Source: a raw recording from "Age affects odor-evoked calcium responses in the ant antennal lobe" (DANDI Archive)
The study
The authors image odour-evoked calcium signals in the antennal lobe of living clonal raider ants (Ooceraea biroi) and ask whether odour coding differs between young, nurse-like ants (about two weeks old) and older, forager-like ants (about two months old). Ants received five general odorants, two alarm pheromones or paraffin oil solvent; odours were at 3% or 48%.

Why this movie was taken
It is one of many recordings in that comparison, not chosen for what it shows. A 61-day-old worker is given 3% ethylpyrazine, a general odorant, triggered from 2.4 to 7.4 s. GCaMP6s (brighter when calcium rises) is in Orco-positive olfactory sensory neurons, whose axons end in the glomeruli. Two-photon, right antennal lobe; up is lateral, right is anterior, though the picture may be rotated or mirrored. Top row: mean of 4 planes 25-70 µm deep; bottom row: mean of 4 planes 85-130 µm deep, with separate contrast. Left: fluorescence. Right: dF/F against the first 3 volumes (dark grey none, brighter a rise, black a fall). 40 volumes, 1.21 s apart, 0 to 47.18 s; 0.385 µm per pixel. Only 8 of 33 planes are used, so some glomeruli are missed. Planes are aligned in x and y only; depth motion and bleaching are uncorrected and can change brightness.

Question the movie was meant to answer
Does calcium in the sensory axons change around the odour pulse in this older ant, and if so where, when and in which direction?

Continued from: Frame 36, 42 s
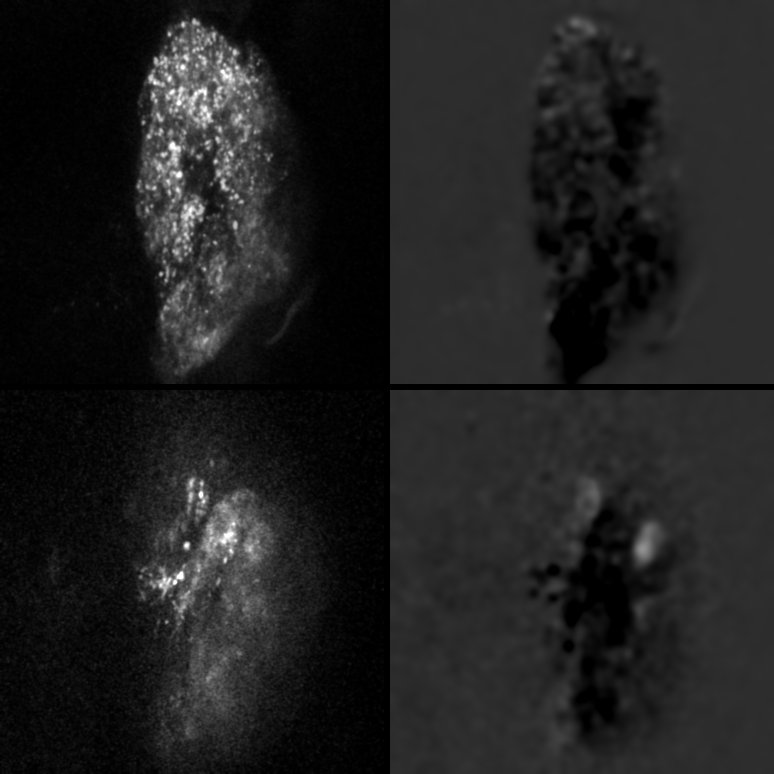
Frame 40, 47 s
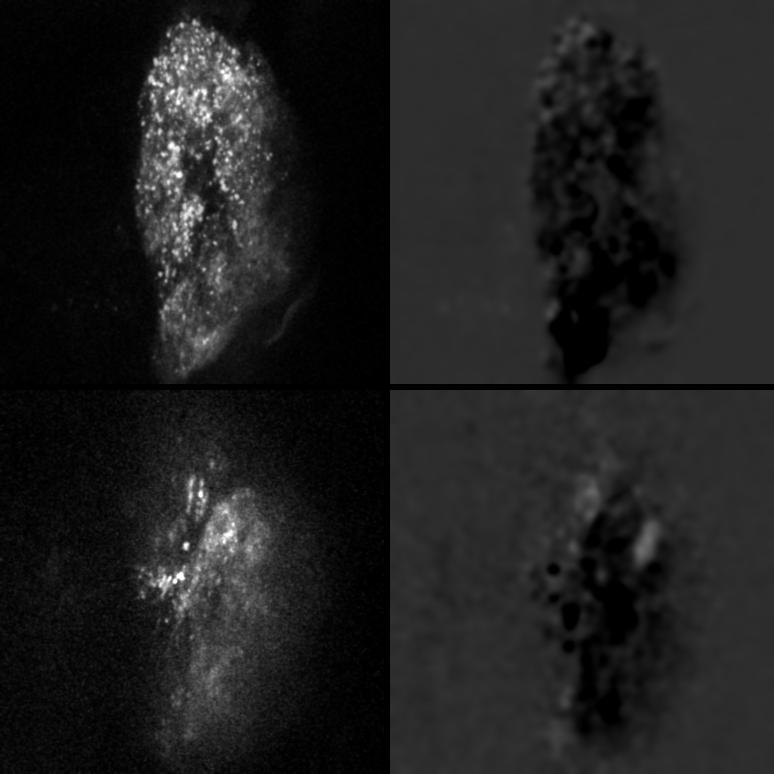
The anterior group of deep sensory terminals continues to lose its raised GCaMP6s signal as the recording ends, almost 40 s after the pulse should have stopped. The oval falls from about 38% above baseline at 44 s to 22 to 25% at 46 and 47 s, roughly half its plateau, while the surrounding neuropil changes little. This fits slow recovery of the active axons. Movement still contributes, since the oval narrows at 46 s and the deep lateral oval disappears at 44 s and returns by 47 s.

The shallow medial terminals and deep neuropil remain low. The small spot near the medial end of the deep neuropil stays darker than its surroundings, so focal inhibition remains a candidate, but with no recovery to confirm it.

This recording therefore shows no convincing excitation during the pulse itself, but one focal rise that begins just after its scheduled end, lasts more than 30 s and partly recovers. Because the same group rises in another ethylpyrazine trial in this ant and not with isopropanol, it probably is a response to ethylpyrazine. The unsampled planes could hold others.

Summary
Orco-positive sensory neurons carry odour signals from the antenna to the antennal lobe, where spikes admit calcium into their terminals and trigger transmitter release. In insects generally, axons sharing a receptor fill one glomerulus. GCaMP6s reports calcium in these terminals, before any processing by unlabelled lobe neurons.

At 0 s no terminal group stood out. During the pulse (2.4 to 7.4 s) the deep neuropil dimmed and recovered between volumes, and the shallow terminals darkened patchily, probably mainly because the tissue moved. One compact group, about 13 by 7 µm on the anterior side of the deep neuropil, first rose distinctly at 8 s, jumped between 10 and 12 s and reached a plateau of 40 to 50% above baseline from about 18 s. It declined from about 38 s to roughly half that level by 47 s, without reaching baseline. A deep lateral group brightened and faded repeatedly, even before the odour, which fits depth motion better than firing. The shallow medial terminals and most deep neuropil stayed low to the end.

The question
Calcium does change, with one likely response: an increase in a single glomerulus-like group of terminals on the anterior side of the deep neuropil. It is absent at 0 and 5 s, clear at 12 s, still high at 30 s and partly recovered at 47 s. The same group rises at 8 to 10 s in another ethylpyrazine trial in this ant, but not when the ant receives isopropanol, although slow dimming occurs there too. This makes depth drift or chance activity unlikely as the main cause. The rise is late against the nominal pulse, probably in part because odour takes time to reach and leave the antenna. Falls are less certain. The broad ones (12, 30 and 47 s) mix movement and bleaching with possible inhibition, but one small spot at the medial end of the deep neuropil darkens more than its surroundings, as it does in the repeat trial. Two trials and one comparison odour, without the solvent control and in 8 of 33 planes, cannot show how widely this odour acts or whether age matters.

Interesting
1. One terminal group stays raised for over 30 s after a five-second pulse. I have fairly high confidence that it is calcium, because it repeats with the odour, and less in why it lasts: lingering odour, persistent firing or slow clearance. A deep group in two other older ants also brightens at about 10 s with this odour, on the anterior side in one of them. An odour-concentration sensor at the antenna, with recordings of sensory firing, would separate these.

2. Some terminals may be inhibited. The shallow medial terminals stay darker than the lateral ones, and a deep medial spot darkens focally, in both ethylpyrazine trials. In the repeat, the medial terminals and the deep neuropil later brighten strongly, long after the odour, so bleaching has not silenced their indicator. Tilt or depth drift could still contribute. A calcium-insensitive red marker would expose motion; blocking GABA receptors should relieve presynaptic inhibition but not direct suppression at the receptor.

3. The terminals look densely punctate in the shallow lobe and along one deep margin, but smoother in the deep neuropil (0 s). The texture is clear; its cause is not. It could mean differences in terminal swellings, indicator accumulation or only scattering at depth. Staining fixed brains for presynaptic proteins and GCaMP, imaged at high resolution, would tell.

